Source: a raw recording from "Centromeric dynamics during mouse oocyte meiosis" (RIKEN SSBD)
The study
A collection of confocal time-lapses of mouse oocytes in meiosis, on SUMO, PIAS ligases, Sgo2 and PP2A at centromeres, and on centromeric cohesion.

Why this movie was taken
It is one of several recordings of oocytes expressing a dominant-negative PIAS tethered to kinetochores (mNeonGreen-PIAS(dn)-Rec8f-CENP-C). Here the Rec8 fragment is, by its name, non-cleavable (nc; "mut" in the file name probably means this); companion movies use a cleavable fragment. It was not chosen for what it shows and may be uneventful. Left panel: fluorescence, maximum projection of 10 planes 2.6 µm apart; green is mNeonGreen on the fusion, magenta is H2B-mCherry (chromosomes). Right panel: transmitted light, middle plane only. 0.119 µm per pixel, 30 µm field. 161 frames, about 5.86 min apart, 0 to 937.1 min; the stage at the first frame is not recorded. Whole-field jumps are probably the microscope re-centring on the chromosomes. Images are smoothed, gamma 0.8, with one fixed contrast per channel, so a weak channel can show mostly background. Bleaching is uncorrected. Two frames are missing and black. Depth is lost in the projection.

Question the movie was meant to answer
With the non-cleavable fusion, where is the green signal over time, does it change, and how do the chromosomes behave?

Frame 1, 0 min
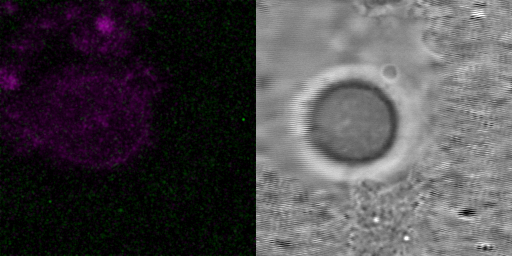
The oocyte is still in prophase I arrest, with its nucleus, the germinal vesicle, intact. In transmitted light, smooth nucleoplasm gives way to granular cytoplasm and contains a large, sharp-edged nucleolus about 10 µm across. H2B-mCherry forms a faint shell overlying the nucleolus, with a few brighter clumps beside it. This is decondensed chromatin around the nucleolus, and the clumps are probably chromocentres, where pericentromeric heterochromatin gathers. No individual bivalents are resolved.

When meiosis resumes, the envelope normally breaks down, homologous pairs condense and a spindle aligns them. At anaphase I, separase cleaves Rec8 cohesin along the arms, while Sgo2-PP2A protects it at centromeres so that sisters stay together until meiosis II.

The fusion uses CENP-C to place a dominant-negative PIAS, a SUMO ligase, at kinetochores, presumably to disturb local SUMOylation. A cleavable Rec8 linker should let separase release the mNeonGreen-PIAS portion; the non-cleavable version used here should keep it attached through anaphase, if the oocyte gets there.

No mNeonGreen rises above noise now, so the fusion has not detectably gathered at centromeres. It may be barely expressed so far, or spread too thinly to register; this frame cannot distinguish these.

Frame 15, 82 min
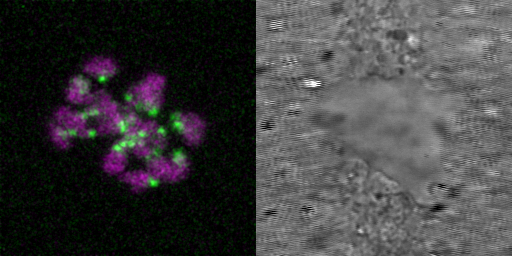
The oocyte has resumed meiosis and is now in prometaphase I. Its nucleolus is intact at 41 min but shrunken and ragged at 47 min, when the nuclear border still shows. By 53 min the border is gone and only a remnant about 3 µm wide is left, so the envelope probably broke down between 47 and 53 min. In other oocytes, rising CDK1 activity drives these steps and condensation. The faint H2B-mCherry shell has become compact, brighter bodies, probably bivalents, gathered within about 18 µm but not yet on a plate. An organelle-poor zone surrounds them, where a spindle is probably assembling.

The fusion reached the chromosomes as soon as the envelope opened: mNeonGreen is barely above noise at 53 min, forms distinct foci by 59 min, and roughly triples over the chromosomes by 70 min. Many foci at 82 min sit at the ends or edges of chromosomes, as expected for telocentric mouse centromeres. Such quick arrival suggests a dispersed pool gaining access, or CDK1 strengthening CENP-C binding, though new synthesis may contribute.

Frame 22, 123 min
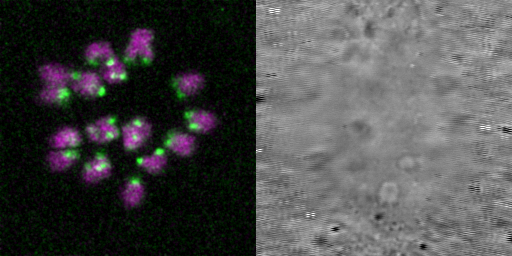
The oocyte is still in prometaphase I, and its bivalents have individualised and moved outward, probably over the surface of a growing microtubule ball. They stay clustered until 94 min, then part from 105 min. By 123 min most are distinct, compact bodies around a largely chromosome-free centre, and the group has grown from about 16 × 18 µm to 21 × 21 µm. The organelle-poor zone also widens and loses its sharp border, as expected if the spindle is growing, although microtubules are unlabelled.

Many peripheral bivalents point their mNeonGreen foci inward and their arms outward. In other mouse oocytes, microtubules and kinesins push arms outward while kinetochores stay nearer the spindle, so similar forces are likely here. Several bivalents carry two separated foci, probably one per homologue's fused sister kinetochores.

The fusion stays concentrated at centromeres without a clear change in brightness. It has therefore not blocked individualisation, but there is no metaphase plate yet, and its effect on cohesion remains untested.

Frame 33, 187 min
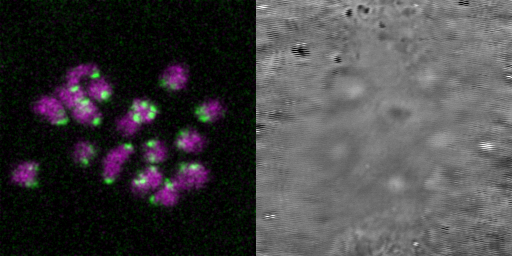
The oocyte is still in prometaphase I, but the chromosome ring is giving way to a less orderly, flatter arrangement. Until 152 min most peripheral bivalents lie around an open centre with their mNeonGreen foci facing inward. From 164 min they regroup, and by 187 min several crowd into clusters while others occupy the former interior. The group now measures about 25 × 17 µm, against 21 × 21 µm at 123 min. The microtubule ball may be elongating toward bipolarity, but rotation of the spindle in projection could look similar.

One bivalent at 187 min is stretched to about 4–5 µm with a focus at each end, as expected if its homologues are being pulled toward opposite poles while arm cohesion holds. Most others show no such alignment, so stable bi-orientation is probably rare so far. One bivalent has stayed apart from the group since about 146 min, and there is no plate.

The fusion remains at centromeres without clear loss. Groups of four or five foci probably reflect overlapping bivalents rather than separated sisters.

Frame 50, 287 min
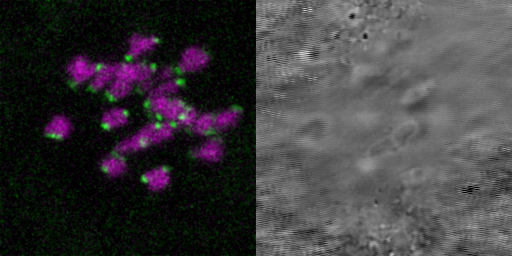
The oocyte is still in prometaphase I, but many bivalents have begun to bi-orient on what is probably now a bipolar spindle. They first scatter again, to about 27 × 24 µm at 223 min, so the flattening at 187 min was not steady progress toward a plate. From 234 min, many lie parallel and stretched, with mNeonGreen foci at opposite ends, as expected when homologous kinetochores are pulled apart while chiasmata and arm cohesion resist. By 252–269 min most have gathered into a loose band across that shared axis.

Alignment remains unstable: by 287 min the band is ragged, several bivalents lie outside it, and one outlier carries both foci on the same side, so it is probably not bi-oriented. Attachment correction is common at this stage, about four hours after envelope breakdown, and cannot be blamed on the fusion without a control.

The fusion stays at centromeres, but its total signal there is now about half that at 129 min, while H2B-mCherry is almost unchanged. Depth would weaken both, so bleaching or gradual loss of the fusion is more likely. No homologue separation is evident.

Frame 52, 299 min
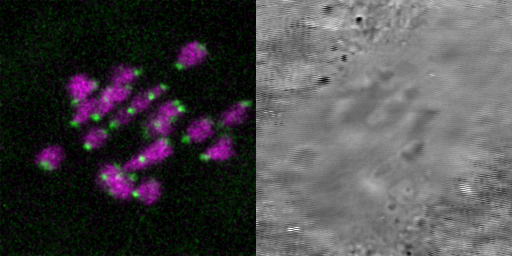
The oocyte remains in prometaphase I, but its central bivalents are now pulled more consistently along one axis, so bipolar tension is probably increasing. At 287 min they lie in a tangled band; at 293 min they separate from one another, and by 299 min several form parallel, elongated bodies with mNeonGreen foci toward opposite ends. This shared direction suggests that homologous kinetochores face opposite poles while chiasmata and arm cohesion still join them.

Congression has not kept pace. One bivalent still carries its detectable foci on its outer side and stays apart, and others remain scattered on both sides of the band, so there is no plate.

One thin track carries four foci in a row over about 7 µm. Two overlapping bivalents are the simplest explanation; split sister kinetochores cannot be excluded in projection, but premature homologue separation is not established. The fusion remains at centromeres without clear loss.

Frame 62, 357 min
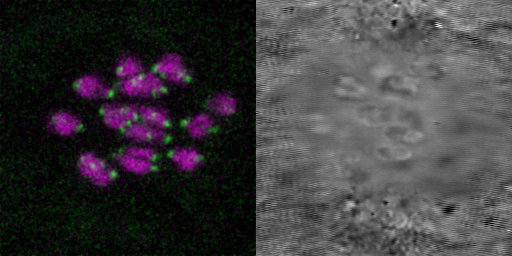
The oocyte is still in prometaphase I. Its bipolar array has swung round, and the bivalents have drawn closer together without forming a plate. Between 316 and 340 min the shared direction of the bivalents turns by roughly 30°, and the organelle-poor zone turns with it. The whole spindle, or the oocyte, therefore probably rotated rather than individual chromosomes.

The group's widest span falls from at least 28 µm at 310 min to about 22 µm by 328 min, as bivalents far from the middle move inward, but little after that. Many bivalents carry mNeonGreen foci at opposite ends along the common axis, consistent with bi-orientation. At 357 min several remain toward either pole, so tension has outpaced congression.

The four-focus track does not persist, which favours overlapping bivalents over split sisters. Some central bivalents look shorter than at 346 min; fluctuating tension or tilt could explain this. The fusion stays at centromeres, with some foci fainter, possibly from bleaching or depth. No homologue separation is evident.

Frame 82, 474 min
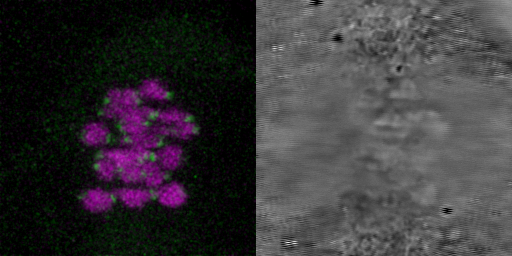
The oocyte has now gathered its bivalents toward the spindle equator, forming a loose, thick plate about seven hours after envelope breakdown. This is late prometaphase I rather than a settled metaphase. Congression is slow at first: the bivalent axis swings about 35°, bivalents stay scattered toward both poles with one small group far off to one side, and the span along the spindle falls only from about 23 µm at 357 min to about 17–18 µm at 416 min. Between 416 and 457 min most stragglers move in, the axis swings back, and the span reaches about 14 µm. The organelle-poor zone now extends to both sides of the chromosome band, as expected for a bipolar spindle with a central plate.

The plate is not stable. At 474 min it is more ragged than at 457 min, with three bodies side by side along the axis at one edge.

The fusion still marks centromeres, but its total signal has fallen by about half since 357 min, while H2B-mCherry fell by less than a fifth. Bleaching or gradual loss could explain this better than depth. Coordinated homologue separation is not visible, so cohesin cleavage remains untested.

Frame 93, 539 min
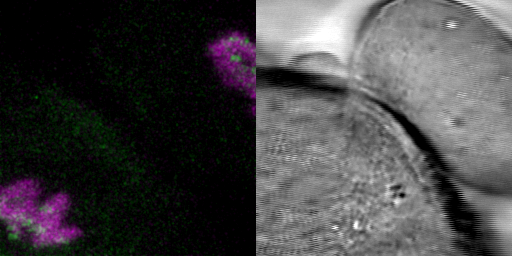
The oocyte has entered anaphase I and divided its chromosomes into two groups. Until 515 min the bivalents remain in one thick plate, 12–14 µm along the spindle, that tilts and rights itself but never becomes flat. At 521 min, about eight hours after envelope breakdown, homologues are already parting: the chromosomes span about 20 µm, with one set on each side, many mNeonGreen foci on the outer edges, and several bodies still between the sets. By 527 min the two groups lie roughly 20 µm apart, and by 539 min about 30 µm. One overlies a large rounded body beyond the oocyte's edge, probably the forming first polar body; one plane cannot show whether cytokinesis is complete.

This abrupt separation implies that separase has cut endogenous Rec8 along the arms. In the group left in the oocyte, arms trail toward the division site while most mNeonGreen foci lie on the poleward side, as expected when kinetochores lead.

Foci persist on both groups, so anaphase has not released all the fusion, as predicted for a non-cleavable linker; partial loss cannot be excluded. The construct has not blocked homologue separation. The bodies in between are no longer seen from 527 min, so no lasting laggard is visible, but cropping prevents counting.

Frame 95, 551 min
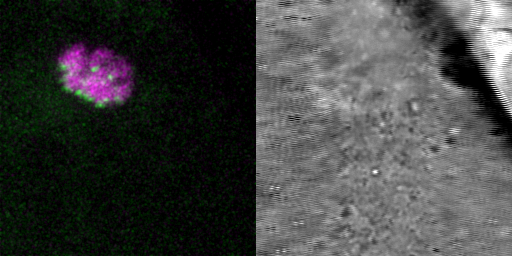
The oocyte is in late anaphase or telophase I, and its retained homologues are packing into one compact mass. At 545 min chromosome arms still protrude toward the division site; by 551 min they have largely drawn in, leaving a rounder body about 9 × 7.5 µm. Loss of pulling tension as the anaphase spindle is remodelled could explain this, although a change in viewing angle may contribute. The mass also lies nearer the oocyte edge, about 10 µm away instead of 16 µm. It may be moving back toward the cortex, where mouse meiosis II spindles normally form, but one transmitted-light plane cannot exclude rotation.

The fusion remains at centromeres about 30 min after separation was first seen. A row of mNeonGreen foci lines the side facing away from the polar body, with a few foci over the mass. This supports a linker resistant to separase. Relative to H2B-mCherry, mNeonGreen over the mass is about twice its level on the plate. Renewed loading of the fusion could cause this, but tight packing and a change of depth may also contribute. The polar-body chromosomes have left the field.

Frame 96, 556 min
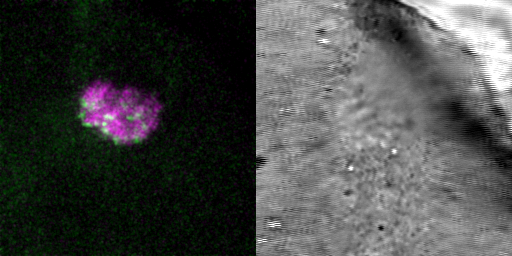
The oocyte is still in late anaphase or telophase I, and its retained chromosomes stay packed as one mass of nearly unchanged size, about 10 × 8 µm. The arms therefore drew in mainly before 551 min. The mass itself has probably rolled: mNeonGreen foci that mostly lined its edge facing away from the polar body now also lie well inside its outline. Centromeres turning toward the viewer explain this more simply than individual chromosomes rearranging within five minutes.

An organelle-poor strip now lies between the mass and the cortical border, as expected for a remnant of the anaphase spindle, although microtubules are unlabelled. The border appears closer, roughly 7 instead of 10 µm from the mass centre, but it is blurred, and the same tilt could shorten this distance.

The fusion persists at centromeres about 35 min after separation was first seen, still consistent with a separase-resistant linker. One or two elongated interior foci could be adjacent centromeres, so they do not show sister separation.

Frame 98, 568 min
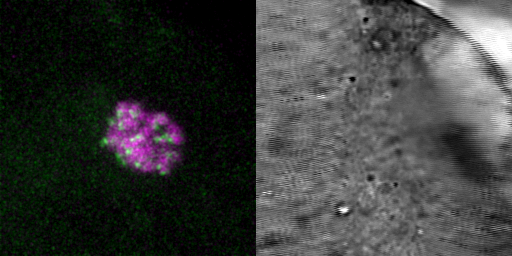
The oocyte is probably moving from telophase I toward meiosis II, and its retained chromosomes are loosening slightly rather than forming a nucleus. The H2B-mCherry mass stays condensed but becomes more lobed, with notches and a small gap on the side toward the cortical border by 568 min, and it is now about 9 × 8.5 µm. Mouse oocytes normally enter meiosis II without decondensing their chromosomes or rebuilding a nucleus. Further tilt or a change in focus could also make the lobes clearer, so the loosening is provisional.

The fusion persists at centromeres about 47 min after separation was first seen, strengthening the case that separase does not release it. mNeonGreen foci are distinct both at the edge and over the mass, and several keep their relative positions, so little shuffling is occurring. Some lie close together, but overlapping chromosomes prevent assigning them to sister centromeres.

The mass and cortical border shift together, giving no clear evidence of further approach. The organelle-poor strip is less distinct; a dissolving spindle remnant or a changed plane could explain that.

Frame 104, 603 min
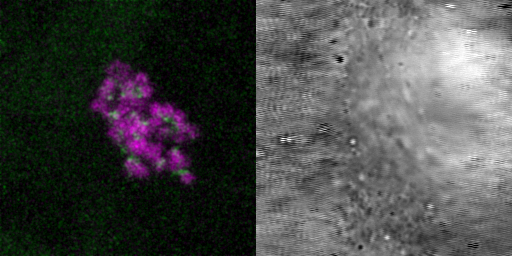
The oocyte is now probably in prometaphase II: its retained chromosomes spread apart without passing through a nucleus, as meiosis II spindle assembly would produce. The H2B-mCherry mass changes little until 580 min, then lengthens from 586 min, fastest after 592 min, reaching about 17 × 9 µm by 603 min. It is now ragged, with gaps and some bodies protruding at one end. This supports the loosening that was provisional at 568 min, and tilt alone would not separate the bodies. Pushing and pulling by new microtubules are likely, but no plate or orderly axis is visible.

The fusion stays at centromeres about 82 min after separation was first seen, still fitting a separase-resistant linker. Its signal relative to H2B-mCherry peaks at 580 min, about three times the plate value, then falls back to near the plate value by 603 min. H2B-mCherry does not fall in total, so neither bleaching nor a change in depth explains this readily. Spreading may thin out overlapping foci and diffuse mNeonGreen, and some fusion gained after anaphase may leave again. The foci therefore return to roughly their pre-anaphase level rather than vanish. Paired or separated sisters cannot be distinguished in these overlapping bodies.

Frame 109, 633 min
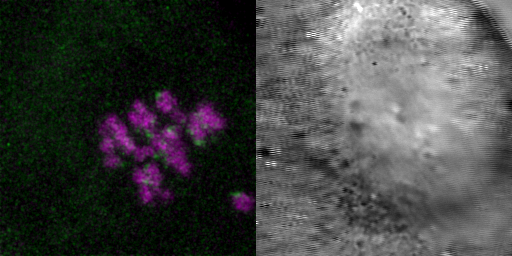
The oocyte is probably still in prometaphase II, and its chromosomes individualise further as a new spindle grows among them. H2B-mCherry bodies part from 615 min and scatter most at about 621 min, over roughly 18 × 16 µm. By 633 min the main group has drawn in to about 15 × 14 µm, still with gaps and no plate or shared axis. The wide organelle-poor zone around them is expected for a developing spindle, although microtubules are unlabelled.

One chromosome body left the group between 603 and 615 min and stays apart. Its mNeonGreen signal faces the group, so its centromere probably points toward the spindle while microtubules push the arms outward. It holds about 3% of the retained H2B-mCherry signal at 615 min. A paired dyad should average 5% and a single chromatid 2.5%, so it may be a chromatid, but a small chromosome's dyad would also fit.

The fusion persists at centromeres about 112 min after separation was first seen. Its signal relative to H2B-mCherry is steady after 603 min, which argues against ongoing rapid release. Sister separation remains unestablished.

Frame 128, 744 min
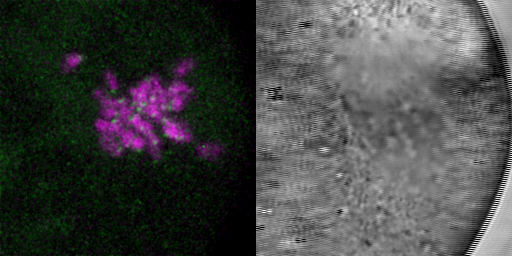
The oocyte remains in prometaphase II. Its spindle has probably become bipolar, but congression is incomplete about 3.7 hours after homologue separation. At 650–668 min the chromosomes form a rounded group with small openings. By 709 min they form a sloping band with outliers on opposite sides, and faint streaks in the organelle-poor zone are probably spindle fibres. The main group has tightened from about 15 × 14 µm to 12 × 10 µm, yet by 744 min it is ragged, with elongated bodies along the presumed spindle axis and no flat plate.

The outliers change in number and position: none is visible at 650 min, although the earlier one lay at the field edge; three are out at 709 min; and at 744 min two clear ones remain on opposite sides, about 19 µm apart. Most isolated outliers hold about 2.5–4% of the retained H2B-mCherry signal. Isolated bivalents in meiosis I held about 5.5% of the total, so whole dyads should carry a similar share here. Parted sister chromatids therefore become likely for some outliers, although small chromosomes or depth could lower single values. Single chromatids cannot bi-orient, and unstable attachments may add to the disorder.

The fusion persists. Weak mNeonGreen foci lie mostly within the group, centromeres inward and several arms outward, with no clear further loss. No coordinated anaphase II is visible.

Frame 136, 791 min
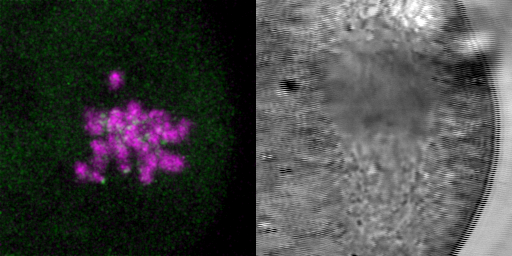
The oocyte remains in prometaphase II about 4.5 hours after homologue separation, and its spindle can recover stray chromosomes but not hold all of them in alignment. The two outliers on opposite sides at 744 min approach the main group, one by about 761 min and the other by 773 min, so both are probably captured and pulled in. A third body, just parting at 744 min, stands clear at 750–756 min and is also recovered. For a short time no chromosome is clearly isolated. By 791 min one body stands apart again, about 7 µm from the group's centre and inside the organelle-poor zone, probably toward a spindle pole. Several others hang from the group's opposite edge.

The group itself changes between loose, rounded and wider shapes, ending at about 14 × 10 µm without a flat plate. Repeated attachment correction could explain this, as could lost sister cohesion, which leaves single chromatids unable to bi-orient; spindle rotation may also contribute. The outliers at 750–761 min hold about 2.5–4% of the retained H2B-mCherry signal, again closer to a chromatid than to an average dyad.

The fusion persists as weak mNeonGreen foci, mostly inside the group, without clear further loss. No anaphase II is visible.

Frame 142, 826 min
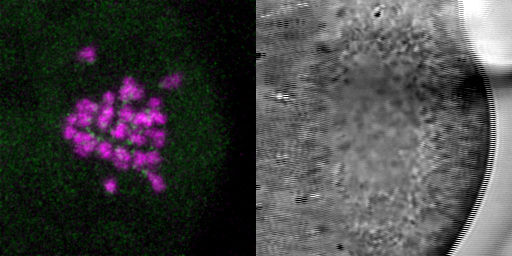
The oocyte is still in prometaphase II, and its chromosomes are losing alignment. The stray near one presumed pole, probably the same body throughout, jumps from about 7 to 13 µm from the group centre by 797 min, then stays roughly 10–12 µm away. More bodies leave the opposite side from 797 min, and others leave obliquely from 808 min. By 826 min several stand apart on both sides, spanning about 17 µm, and the group has loosened into separate bodies.

Two facing rows, clearest at 820–826 min, are not anaphase II: weak mNeonGreen foci line the gap between them, whereas kinetochores would lead outward. Several strays also point one focus toward the group, arms outward, as polar ejection forces would produce.

The four strays isolated at 820 min average about 3% of the retained H2B-mCherry signal each. An average dyad should hold 5%, and isolated bivalents in meiosis I held about 5.5%. This favours parted sister chromatids among the strays, although small chromosomes remain possible. About 26 bodies can be made out at 826 min, but counting the 20 bivalents of meiosis I the same way gives 20–27, so the count alone shows nothing. Unstable attachment may act too. The fusion persists at centromeres without clear further loss.

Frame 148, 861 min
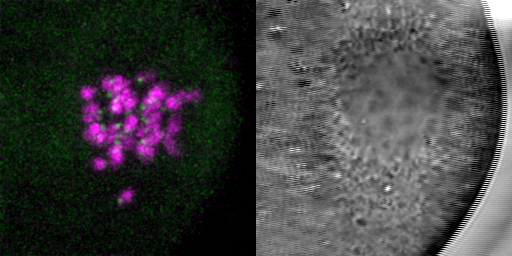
The oocyte remains in prometaphase II. It recovers most of its strays but still forms no plate, about 5.7 hours after homologue separation. The long-isolated body and the others beyond the same side of the group move inward after 832 min and have rejoined it by 849 min. The two facing rows dissolve instead of moving apart, which confirms that they were not anaphase II. By 861 min the group is rounded, about 14 × 11 µm, with most mNeonGreen foci inside and many arms outward. Spindle forces therefore seem to draw centromeres in and push arms out without producing stable bi-orientation.

On the opposite side, one small body reaches about 9–10 µm from the group's centre by 838 min and stays there. Its single detectable focus faces away from the group from 832 to 843 min, lies more to one side at 849 min, and faces away again at 861 min. This suggests kinetochore-led attachment to one pole, unlike earlier strays. The body holds about 2.5–2.7% of the retained H2B-mCherry signal, about half an average dyad, so a single chromatid is the likelier identity; a small mono-oriented dyad remains possible. The fusion persists without clear further loss.

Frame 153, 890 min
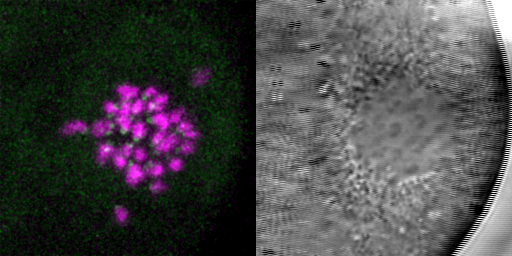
The oocyte remains in prometaphase II about six hours after homologue separation. Its spindle keeps most chromosomes in a rosette but still loses individual ones. One body leaves the group by 867 min and stays outside it. A second comes away beside the long-standing outlier and has probably rejoined by 879 min, and another moves out elsewhere from 884 min. By 890 min three lie about 8–10 µm from the group's centre in different directions.

The new outliers generally point their mNeonGreen focus toward the group, as arm ejection would produce. The long-standing outlier also does so at 873 and 884 min, which weakens the earlier suggestion that its kinetochore was leading it to one pole.

By 884–890 min the main group is nearly circular, about 12–13 µm across, with small openings lined by foci. A plate viewed end-on could look similar. The isolated outliers each hold only about 2–3% of the retained H2B-mCherry signal, as expected for single chromatids and half an average dyad. Different bodies repeatedly give such values, which strengthens the case for parted sisters, although depth may dim some. The 28 or so bodies visible are not decisive, because overlap and open arms disturb such counts. The fusion persists without clear further loss, and there is no anaphase II.

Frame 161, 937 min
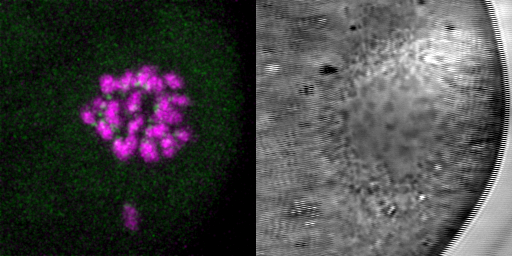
The oocyte ends the recording still in prometaphase II, 6.9 hours after homologue separation, and its spindle is still recovering and losing individual chromosomes. The three outliers at 890 min draw closer or merge with the group by 920 min, but between 920 and 931 min one body near the group's edge is displaced from about 7 to 11 µm from its centre and stays out. At 931 min its mNeonGreen focus faces the group, favouring arm ejection over kinetochore-led pulling. It holds about 2.5% of the retained H2B-mCherry signal, again nearer a single chromatid than an average dyad.

The main group remains a loose rosette, now about 13 × 11 µm. At 908 min several elongated bodies briefly lie parallel to faint, probably spindle, streaks, which makes a flat plate seen end-on less likely.

The fusion persists as weak centromeric foci, consistent with a separase-resistant linker. Absence of anaphase II is expected, since unfertilised oocytes normally arrest at metaphase II; the lasting misalignment is more notable. Parted sister chromatids, which cannot bi-orient, are now a probable cause, and unstable attachments may contribute. Other work finds that SUMO and PIAS are required to keep pericentromeric cohesin after anaphase I (PMC12436617), so a dominant-negative PIAS held at kinetochores could weaken it, but attributing this to the fusion needs controls.

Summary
Meiosis separates homologues, then sister chromatids, by removing Rec8 cohesin in two steps: from arms at anaphase I, and from centromeres at anaphase II.

This oocyte begins with an intact germinal vesicle, which breaks down between 47 and 53 min. The fusion marks centromeres by 59 min. Bivalents spread, probably around a microtubule ball (123 min), then stretch with mNeonGreen foci at opposite ends (234–299 min), consistent with bi-orientation. Most reach a thick, unstable plate by 457 min. Homologues are parting by 521 min, which implies that arm cohesin was cleaved. One set moves toward the probable polar body and leaves the field.

The retained chromosomes pack together (551–580 min) without forming a nucleus, then spread from 586 min as meiosis II probably begins. Until 937 min they form loose bands and rosettes, with strays leaving and returning. Neither a stable, flat plate nor anaphase II appears. The strays' low H2B-mCherry content favours parted sister chromatids; unstable attachments may contribute.

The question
The movie answers location and behaviour clearly, change mostly, and cause not at all. mNeonGreen appears at centromeres at 53–59 min and lies at opposite ends of many bivalents at 299 min. Its total signal falls about fivefold between 129 and 504 min, far more than H2B-mCherry. A cleavable-linker companion fades similarly before anaphase, so the linker does not explain it; bleaching or turnover could. Foci remain on both chromosome groups at 527–539 min, so homologue separation does not release them all. Relative to H2B-mCherry the retained set's signal then rises about threefold by 580 min, returns to near the plate value by 603 min, and weak foci persist to 937 min. Two other non-cleavable oocytes also brighten relative to H2B after anaphase I, whereas in one cleavable companion the foci halve and stay faint. This fits a separase-resistant linker, though depth and the chromosome set followed differ between oocytes. Chromosomes complete anaphase I but stay misaligned in meiosis II. A companion with the same fusion does form a plate, with strays, so this outcome varies. Blaming the fusion needs fusion-free controls and cleavable-linker oocytes followed through meiosis II.

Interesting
1. *Probable sister separation.* Isolated bodies after 615 min hold about 2.5–3% of the retained H2B-mCherry signal, against about 5.5% of the total for isolated bivalents in meiosis I. Dyads should give a similar 5%, and single chromatids 2.5%. Confidence is moderate, because small chromosomes and depth also lower the value. Body counts do not help: up to 28 in meiosis II, but 20–27 when only 20 bivalents exist. Loss of cohesion would fit reports that SUMO and PIAS maintain pericentromeric cohesin after anaphase I (PMC12436617). Chromosome spreads with centromere and Rec8 staining would test this.

2. *A transient rise after anaphase I.* The mNeonGreen signal, both in foci and spread over the packed chromosomes, climbs until 580 min and falls as they spread. H2B-mCherry total does not fall with it, so depth alone is unlikely; packing and reversible loading are both possible. Diffuse cytoplasmic signal rises gradually over hours with no obvious jump at anaphase, and may include soluble fusion or autofluorescence. Summed-stack intensities against a stable centromere marker, plus FRAP, could test turnover.

3. *Anaphase I without a flat plate.* Homologues separate from a thick, tilting plate. The checkpoint may tolerate imperfect alignment, as in other mouse oocytes, or the PIAS fusion may weaken it. The timing is clear, the cause unknown. Mad2 and cold-stable microtubule staining, and nocodazole arrest in matched controls, would help.

